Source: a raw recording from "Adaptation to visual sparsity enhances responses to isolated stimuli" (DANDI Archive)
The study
The authors image genetically targeted neurons of the motion-vision pathways in the optic lobe of living, head-fixed Drosophila by two-photon microscopy while the fly views light and dark patterns. They ask how these neurons adapt to stimulus sparsity, that is, whether contrast changes are rare and isolated or dense.

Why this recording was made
It is one of many, covering several cell types; nobody chose it for what it shows, and it may be uneventful. It shows L5 lamina neurons (ON pathway) expressing GCaMP6f (brighter = more calcium; w+; UAS-GC6f/R21A05AD; R31H09DBD/+) in a female, 2-7 days old, in one plane. Top: fluorescence, background subtracted. Bottom: change from each pixel's clip median (grey none, white brighter, black dimmer). The clip is one minute, starting 12.0 min into a 15 min recording: 195 frames, each averaging 4 raw frames, about 0.31 s apart at the stated 13 frames/s (the file also carries a conflicting rate of 3). Stimuli and their times are not recorded; scale is unknown and orientation may be rotated or mirrored. Speckle is photon noise, paired black and white edges may be tissue motion, faint stripes may be stray stimulus light, and whole-image jumps are not neural. Motion and bleaching were not further corrected.

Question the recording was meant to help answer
Does L5 calcium change during visual stimulation, where and when, and does the response depend on stimulus sparsity?

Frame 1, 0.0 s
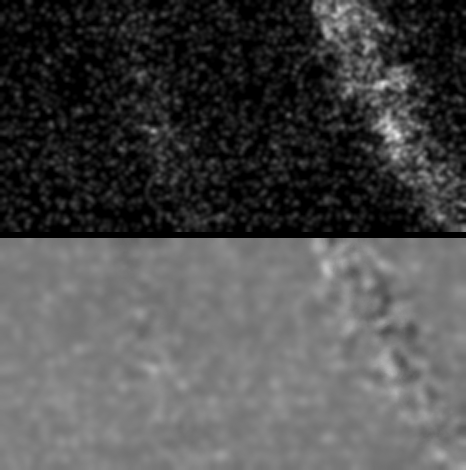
L5 is a lamina neuron repeated once per visual column, each sending an axon into the medulla, where it arborises in layers M1/M2 and M5. From other work, L5 gets little direct photoreceptor input. It is driven largely by L1, which hyperpolarises to light and releases glutamate; a sign inversion, probably through glutamate-gated chloride channels, would let L5 depolarise to brightening and pass an ON signal to medulla neurons such as Mi4. GCaMP6f reports the accompanying calcium. The experiment asks whether these terminals scale their responses according to how rare or dense contrast changes are.

Here many L5 arbors probably form the bright oblique band, with the brighter clumps perhaps individual columnar terminals or differences in expression. A much fainter, roughly parallel strand may be the other arbor layer, but I cannot say which is M1/M2 and which is M5. The terminals hold a measurable resting signal with no layer-wide rise or fall. Their departures from the clip median are small and patchy, lighter mostly along the side facing the faint strand and darker on the other, as expected if the tissue sits slightly displaced toward that strand. This frame therefore shows no identifiable visual response, and without stimulus times it cannot be called an unstimulated baseline.

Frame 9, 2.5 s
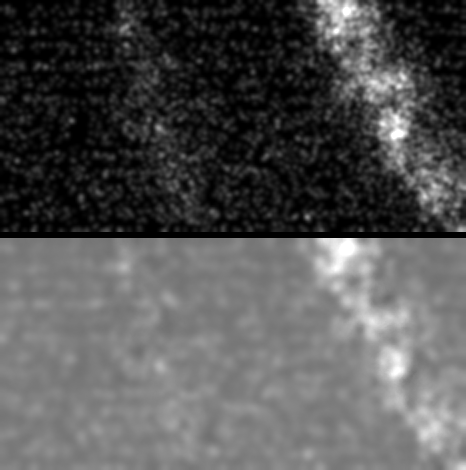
The L5 terminals probably make a small, brief calcium rise at 0.6 s and a larger one by 2.5 s. Summed across its width, the bright layer climbs from near its clip median to about 30% above it at 0.6 s, sags to 15-20% by 1.2-1.8 s, then reaches about 40% at 2.2 s and 60% at 2.5 s. The strand-facing side leads at 2.2 s because the terminals are slightly displaced, but sideways movement only redistributes the signal and cannot raise the total.

A rise shared by many columns within about half a second would fit brightening over much of their visual field: L1 hyperpolarises, its glutamate release falls, and L5 is relieved of inhibition. That cause is a guess, since the stimulus is unknown. Faint stripes hint at stray stimulus light, but this should not favour the terminals. Movement in depth could, and one peak frame cannot exclude it. The faint strand also gains signal at 0.6 and 2.5 s, which is the first hint that it belongs to the same cells.

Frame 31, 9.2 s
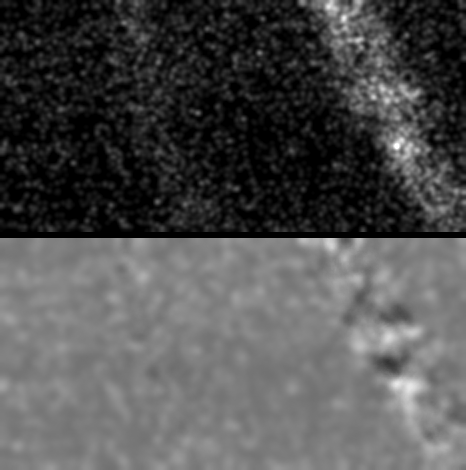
The L5 terminals do not lose the calcium gained at 2.5 s; they keep a raised level and add a run of brief rises to it. Summed across the bright layer, signal dips to about 30% above its median at 3.4 s, returns to about 50% at 3.7-4.0 s, peaks near 70% at 5.2 s, dips again to about 25% at 5.8 s, reaches its highest so far, about 80%, at 6.8 s, and rises once more to about 55% at 8.3-8.6 s. Peaks about one and a half seconds apart riding on an elevated floor fit recurrent drive to many columns, perhaps brightening relayed through L1, arriving before the previous calcium has cleared.

At 6.8 s the brightest clump and the rest of the layer gain by roughly the same fraction, about half over the level at 1-2 s, and the layer is no narrower, so refocusing is a poor explanation. The faint strand lightens with it.

By 9.2 s the alternating light and dark patches mostly mark terminals displaced along the layer, so the dark patches are not inhibited columns; the layer as a whole is still about 20% above its median. Without stimulus times these rises cannot address adaptation to sparsity.

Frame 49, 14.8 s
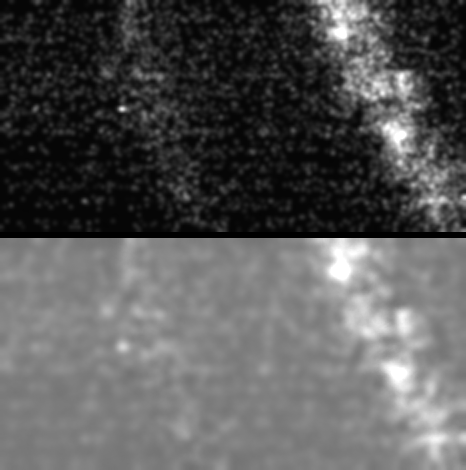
The L5 terminals go through several more probable calcium rises, each starting before the last has fully decayed. Summed across the bright layer, signal is about 50% above its median at 9.5 s, near 15% at 10.2 s, about 65% at 10.8-11.1 s, nearly 70% at 12.3 s and about 30% at 12.9-13.5 s. It then climbs to about 50-55% at 13.8-14.5 s and nearly 80% at 14.8 s, close to the crest at 6.8 s. At 12.6 s the terminals slide far along the layer, so the strong light and dark patches then are displacement.

Repeated rise and partial decay fits recurrent drive to many columns, perhaps L1-relayed brightening. The spacing is about one to two and a half seconds and not regular enough to name a rhythm. The tissue between the layers stays flat, as it should if the change belongs to the labelled cells, although even stray light would have been removed by background subtraction.

At 14.8 s the largest absolute increases fall in clumps, several of them also prominent at 11.1 s. This is what terminals with more indicator would show, and does not by itself mark more strongly driven columns. The faint strand lightens at 10.8-11.1 and 14.8 s, strengthening the case that both arbor layers share the rises. Without stimulus times the sizes of these peaks cannot be read as adaptation.

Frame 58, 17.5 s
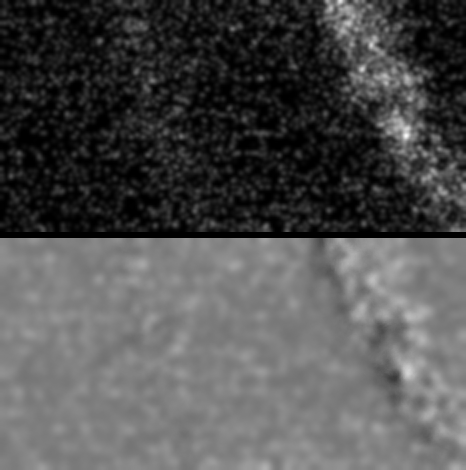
The L5 terminals reach the highest calcium seen so far at 15.1-15.4 s, then return to their median in two falls separated by another rise. Summed across the bright layer, signal is about 85% above its median at 15.1-15.4 s, drops to about 35% by 16.3 s, climbs back to 65% at 16.9 s, and falls to the median by 17.5 s. The slow descent is therefore not one slow clearance. Each fall takes 0.6-0.9 s, as expected of GCaMP6f after drive ceases, and a second bout of drive lies between them. I cannot tell whether a stimulus ended or L5 adapted to one that continued.

Across the layer the gain at the crest is close to proportional: the brightest clump and the rest are both about 1.7 times their level at 17.5 s. That fits terminals with different amounts of indicator sharing one drive, and the layer keeps nearly the same width, which defocus would probably not allow.

The faint strand is lighter along much of its length at 15.1-15.4 s, lighter again near 16.9 s, and fades with the bright layer, good evidence that both arbor layers share the rises. The terminals shift toward the strand around 16.0 s and away from it by 17.5 s, so the final dark edge is displacement, not inhibition.

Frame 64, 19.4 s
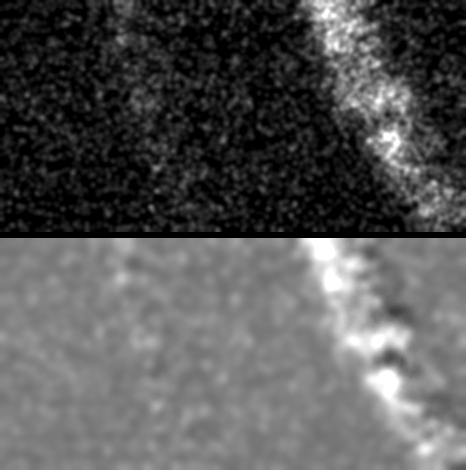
The L5 terminals begin calcium rises again after a short pause. Summed across its width, the bright layer stays within a few percent of its median at 17.5-18.2 s, reaches nearly 40% above it at 18.5 s, dips to about 20% at 18.8 s, and climbs through 45% at 19.1 s to about 70% at 19.4 s. Less than a second separates the end of the last decay from the first of these rises, so the drive shared by these columns, perhaps L1-relayed brightening, can resume quickly.

The terminals swing away from the faint strand at 18.8 s and lie toward it and shifted along the layer at 19.4 s. This makes the strand-facing side bright and the far side dark, and exaggerates local amplitudes. It does not create the increase in the layer's total, which sideways movement would leave nearly unchanged; only a focus change during the same movement could. The faint strand is also modestly lighter at 19.1-19.4 s, which favours a shared rise.

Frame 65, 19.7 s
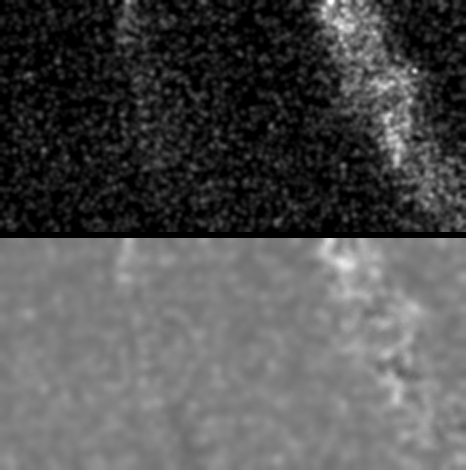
The L5 terminals lose about half of their excess calcium signal within one 0.3 s step: summed across the bright layer, it falls from about 70% to about 33% above the median. They also move back away from the faint strand, so the strong pairing of bright strand-facing side and dark far side largely disappears, which makes the drop look steeper than it is.

A fall of this size is about what GCaMP6f decay allows if drive to L5 stopped just after 19.4 s. In recordings from two other flies of this genotype, layer-wide L5 rises keep roughly 70-75% of their height after one such step and 40% after two. Continued tissue movement or a small focus change may contribute, and the clumps are drawn out, which suggests movement within the averaged frame.

The faint strand is less light than at 19.4 s overall and stays lighter mainly at one end. It is too weak here to add much to the case for a change shared by both arbor layers.

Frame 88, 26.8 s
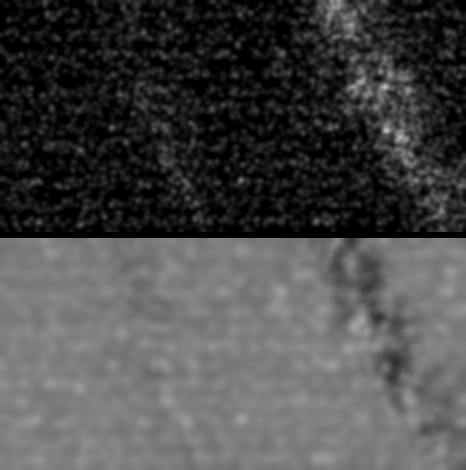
The L5 terminals first fluctuate rapidly, then hold raised calcium for about four seconds, then drop abruptly to the lowest level so far. Summed across the bright layer, signal is back near its median at 20.0 s, shows brief rises of 40-50% at 20.3 and 20.9 s, and is near the median again at 21.5-21.8 s. From 22.2 to 25.8 s it stays about 30-60% above the median, highest at 23.1-24.3 s and still near 45% at 25.5 s. It then falls to the median at 26.2 s, 20% below it at 26.5 s and about 27% below at 26.8 s.

This collapse is the main event. Most of it takes about a second, about the time GCaMP6f would need to decay if drive to the whole layer stopped at once. Darkening, which would depolarise L1 and increase glutamate inhibition of L5, is one possible cause; the end of a stimulus is another. Because the median includes active periods, the low level may simply be resting calcium rather than active suppression.

The faint strand is lighter through 23-25.5 s and falls in the same second, by a similar fraction. The bright layer keeps its width and its pattern of clumps while its signal roughly halves, so loss of focus is unlikely, and bleaching would not act in one second.

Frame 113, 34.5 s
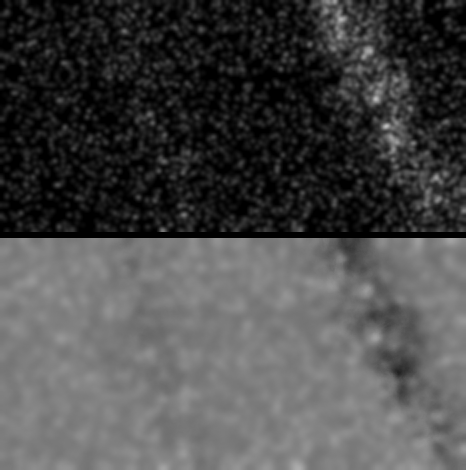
The L5 terminals stay in a low-calcium state, broken by one brief rise. Summed across the bright layer, signal lies 30-40% below its median from 27.4 to 29.8 s. It climbs to just above the median at 30.8 s, falls back to 30% below it within a second, and stays 25-40% below from 31.7 to 34.5 s.

The rise at 30.8 s is probably real calcium: the faint strand lightens at the same time, the layer keeps its width, and the fall afterwards has the roughly half-second half-decay expected of GCaMP6f. It also shows that the terminals can still respond and that bleaching is not the cause of the low level. A level this persistent probably reflects weak or absent drive, with L5 near resting calcium; sustained glutamate inhibition from L1 could look the same.

The darkest spots at 28.6-28.9 and 33.8 s come with bright partners. They mark the brightest clump displaced, strongly toward the faint strand at 33.8 s, and do not show that particular columns are inhibited. A single rise in this interval cannot be called adaptation, since the stimulus itself may have changed.

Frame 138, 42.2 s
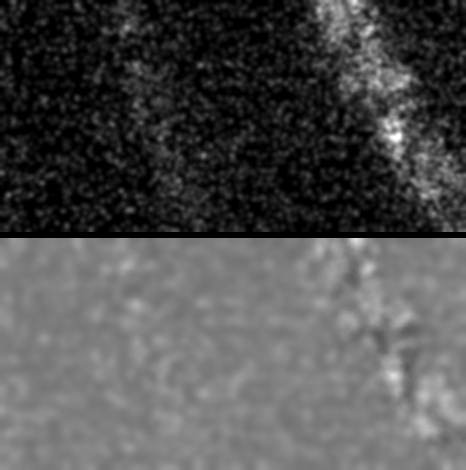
The L5 terminals leave their steady low-calcium state and begin a series of small, brief rises, each followed by a return toward the low level. Summed across the bright layer, signal is about 30% below its median until 35.4 s. It then comes up to or near the median at 35.7, 36.9 and 38.2 s, sinks to 20-35% below between 38.8 and 40.9 s, jumps to slightly above the median at 41.2 s, drops again, and reaches almost 20% above it at 42.2 s, the highest since the drop near 26 s.

Most of these rises appear within one or two 0.3 s frames, which fits short bouts of drive shared by many columns, perhaps L1-relayed brightening, separated by enough time for calcium to clear. The faint strand lightens near 36.9 and 42.2 s, as expected if both arbor layers take part. At 35.7 s the paired light and dark sides also show the terminals shifted away from the strand, so only the increase in the layer's total counts as a rise there.

Faint stripes at 35.7 and 38.2 s may be stimulus light, but they do not consistently accompany L5 rises, so they cannot serve as stimulus times.

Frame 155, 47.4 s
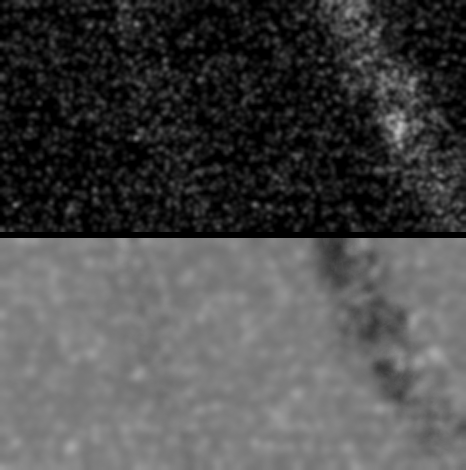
The L5 terminals let the rise at 42.2 s decay and then make two more brief ones, before reaching another deep low at 47.4 s. Summed across the bright layer, signal falls from almost 20% above its median at 42.2 s to about 20% below by 43.1-43.7 s. It peaks again about 10% above at 44.3 s, sinks to nearly 30% below at 45.5 s, returns to the median at 45.8 s with the brightest clumps clearly lighter, and declines to about 35% below by 47.4 s.

Each rise takes one or two frames and loses half its height in about half a second, the rapid onset and slower fall expected of GCaMP6f after short drive. Lows between them are probably resting calcium; renewed L1 inhibition could look the same.

The faint strand lightens near 42.2, 44.3 and 45.8 s and is barely distinguishable at 47.4 s, so both arbor layers probably share these changes, though a common focus change cannot be fully excluded. Lighter patches on the side away from the strand at 47.4 s show some displacement, but the layer's total is clearly down.

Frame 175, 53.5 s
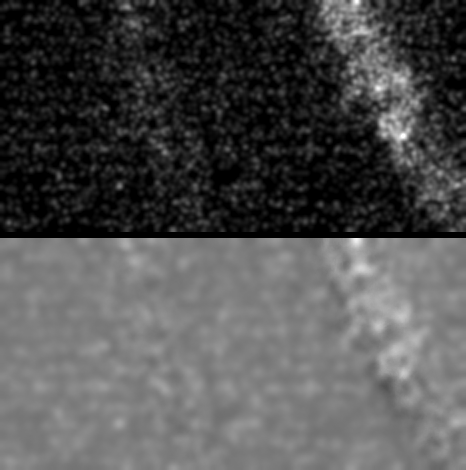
The L5 terminals again alternate between low calcium and brief rises, and the two largest rises of this interval come near its end. Summed across the bright layer, signal goes from about 35% below its median at 47.4-48.0 s to the median at 48.6 s and back to 30% below by 49.5 s. Small rises bring it close to the median at 49.8 and 50.8 s. It then reaches almost 20% above at 52.0 s, falls to nearly 20% below by 52.9 s, and climbs to about 23% above at 53.5 s. There is no smooth recovery: separate rises with falls between them give that appearance when frames are sampled sparsely.

Short bouts of drive shared by many columns, perhaps brightening relayed through L1, would fit. At 53.5 s the layer rises together, with only a thin dark edge facing the faint strand, so displacement explains little of it. The faint strand is lighter at 52.0 and 53.5 s, supporting a rise in both arbor layers. Peaks of similar height at 42.2, 52.0 and 53.5 s argue against progressive bleaching. Without stimulus times, the irregular spacing, from less than a second to about a second and a half, cannot be compared with the spacing of contrast changes.

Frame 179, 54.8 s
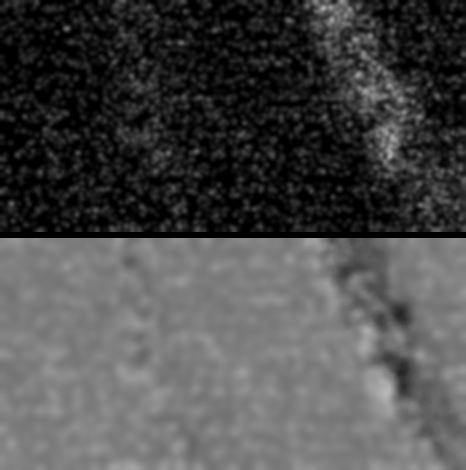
The L5 terminals lose the calcium gained at 53.5 s within about a second. Summed across the bright layer, signal falls from about 23% above its median to the median at 53.8 s, about 10% below at 54.2 s and 20-25% below at 54.5-54.8 s. More than half of the rise is gone after 0.6 s, as expected of GCaMP6f after short drive and as in the earlier brief rises. The faint strand falls with it. The brightest clump and the rest of the layer lose a similar fraction, without the layer narrowing or spreading much, so a calcium event is more likely than refocusing alone.

Movement shapes the fine pattern: paired patches at 54.2 s suggest sliding along the layer, and by 54.8 s the terminals lie toward the faint strand, leaving a dark far side that does not mark inhibited columns. Stripes across the whole field at 54.5 s may be stimulus light, yet L5 is low then and does not rise by 54.8 s; without its timing or polarity, this says nothing about adaptation.

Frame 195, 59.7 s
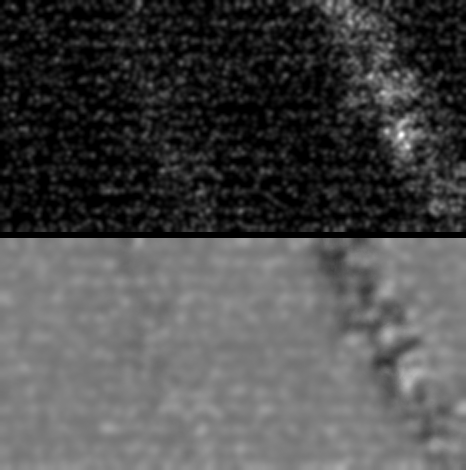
The L5 terminals remain in a low-calcium state for most of this interval, interrupted by one more layer-wide rise near 57.5 s. Summed across the bright layer, signal is 23-28% below its median from 55.1 to 56.6 s and 35% below at 56.9 s. It climbs to near the median at 57.2 s and about 15% above at 57.5 s, then falls back to about 30% below by 58.8 s. The layer is lighter along most of its length at the peak, the faint strand lightens too, and the fall has the roughly half-second half-decay of GCaMP6f, so a short bout of drive shared by many columns is likely. A smaller change near 59.4 s is too close to the noise of movement to interpret.

The terminals lie toward the faint strand at 54.8 s and away from it at 58.2 and 59.7 s, so the final dark strand-facing side and lighter far side are mainly displacement, with the layer as a whole about 20% below its median.

Stripes, possibly stimulus light, cover the field at 57.5 s, during the rise, and again at 58.8-59.7 s without a comparable one. With their timing and contrast unknown, they show neither a response nor adaptation to sparsity.

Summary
L5 neurons repeat once per visual column. From other work they receive their input largely from L1 (PMC10942767) and feed the ON pathway, for example along L1-L5-Mi4-T4 (PMC5435463). Brightening hyperpolarises L1, so less glutamate is released and L5 is probably relieved of inhibition. The bright layer is a row of L5 arbors, and the faint strand very probably their second medulla layer: thin processes run between two such layers in another fly of this genotype.

The movie has two states. Until 25.8 s the L5 terminals keep raised calcium, on average about 40% above the layer's clip median, with many rises on top. The largest are at 6.8 s and 15.1-15.4 s (about 85% above), and the signal dips to the median near 17.5-18.2 and 21.5-21.8 s. Between 25.8 and 26.8 s calcium collapses. It then stays mostly 20-40% below the median, about half of its former level, punctuated by brief rises, including those at 30.8, 38.2, 41.2, 42.2, 44.3, 45.8, 48.6, 52.0, 53.5 and 57.5 s. Most appear within one to three frames and halve in about half a second. Light and dark pairs, as at 19.4, 28.9, 33.8 and 59.7 s, are displacement and do not affect the layer's total.

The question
The movie answers where and when, and not sparsity. L5 signal changes together along the whole visible layer, by a similar fraction in bright clumps and elsewhere, and in the faint strand at the same time. The step near 26 s is too fast for bleaching, and the layer keeps its width and clumps, so a calcium change is much more likely than defocus. The brief later rises decay as L5 responses do in two other flies of this genotype. In those recordings roughly tenfold rises came at nearly the same times in both flies, and an Mi1 recording shares the pattern, so L5 does respond reproducibly to the stimulus. Here the largest level is only about three times the lowest. Those were the first minutes of their recordings and this is the thirteenth, probably with another stimulus, so the difference is not evidence of adaptation. Without stimulus times, polarity or density, no single rise here can be assigned to a visual event, and the step cannot be called adaptation. It is one minute from one fly.

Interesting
1. The L5 layer switches within about a second, near 26 s, from sustained high calcium with overlapping rises to a low floor with separate brief ones. A new stimulus block or change in mean light would explain this most simply; a change in behavioural state is possible. Slow adaptation, which would be gradual, fits poorly. Confidence is high that the signal changed, low on cause. Aligning to the stimulus log, tracking fly movement and co-imaging a calcium-insensitive red marker would separate these.

2. A few clumps dominate the absolute rises, but the brightest clump and the rest of the layer change by nearly the same fraction, about 1.7-fold for 15 s against 17.5 s. The clumps therefore probably hold more indicator, and the columns share one drive, as a wide-field stimulus would give. Confidence is moderate. Receptive-field mapping with local flashes would show whether columns can be driven separately.

3. The faint strand follows the bright layer throughout, including the step and many brief rises, with a correlation near 0.8 within each state. Calcium probably rises together in both arbor layers of the same cells; shared focus changes remain a lesser possibility. Confidence is moderate to high. Imaging single labelled L5 cells in volume, with a red marker, would test whether the two arbors respond with the same size and timing.

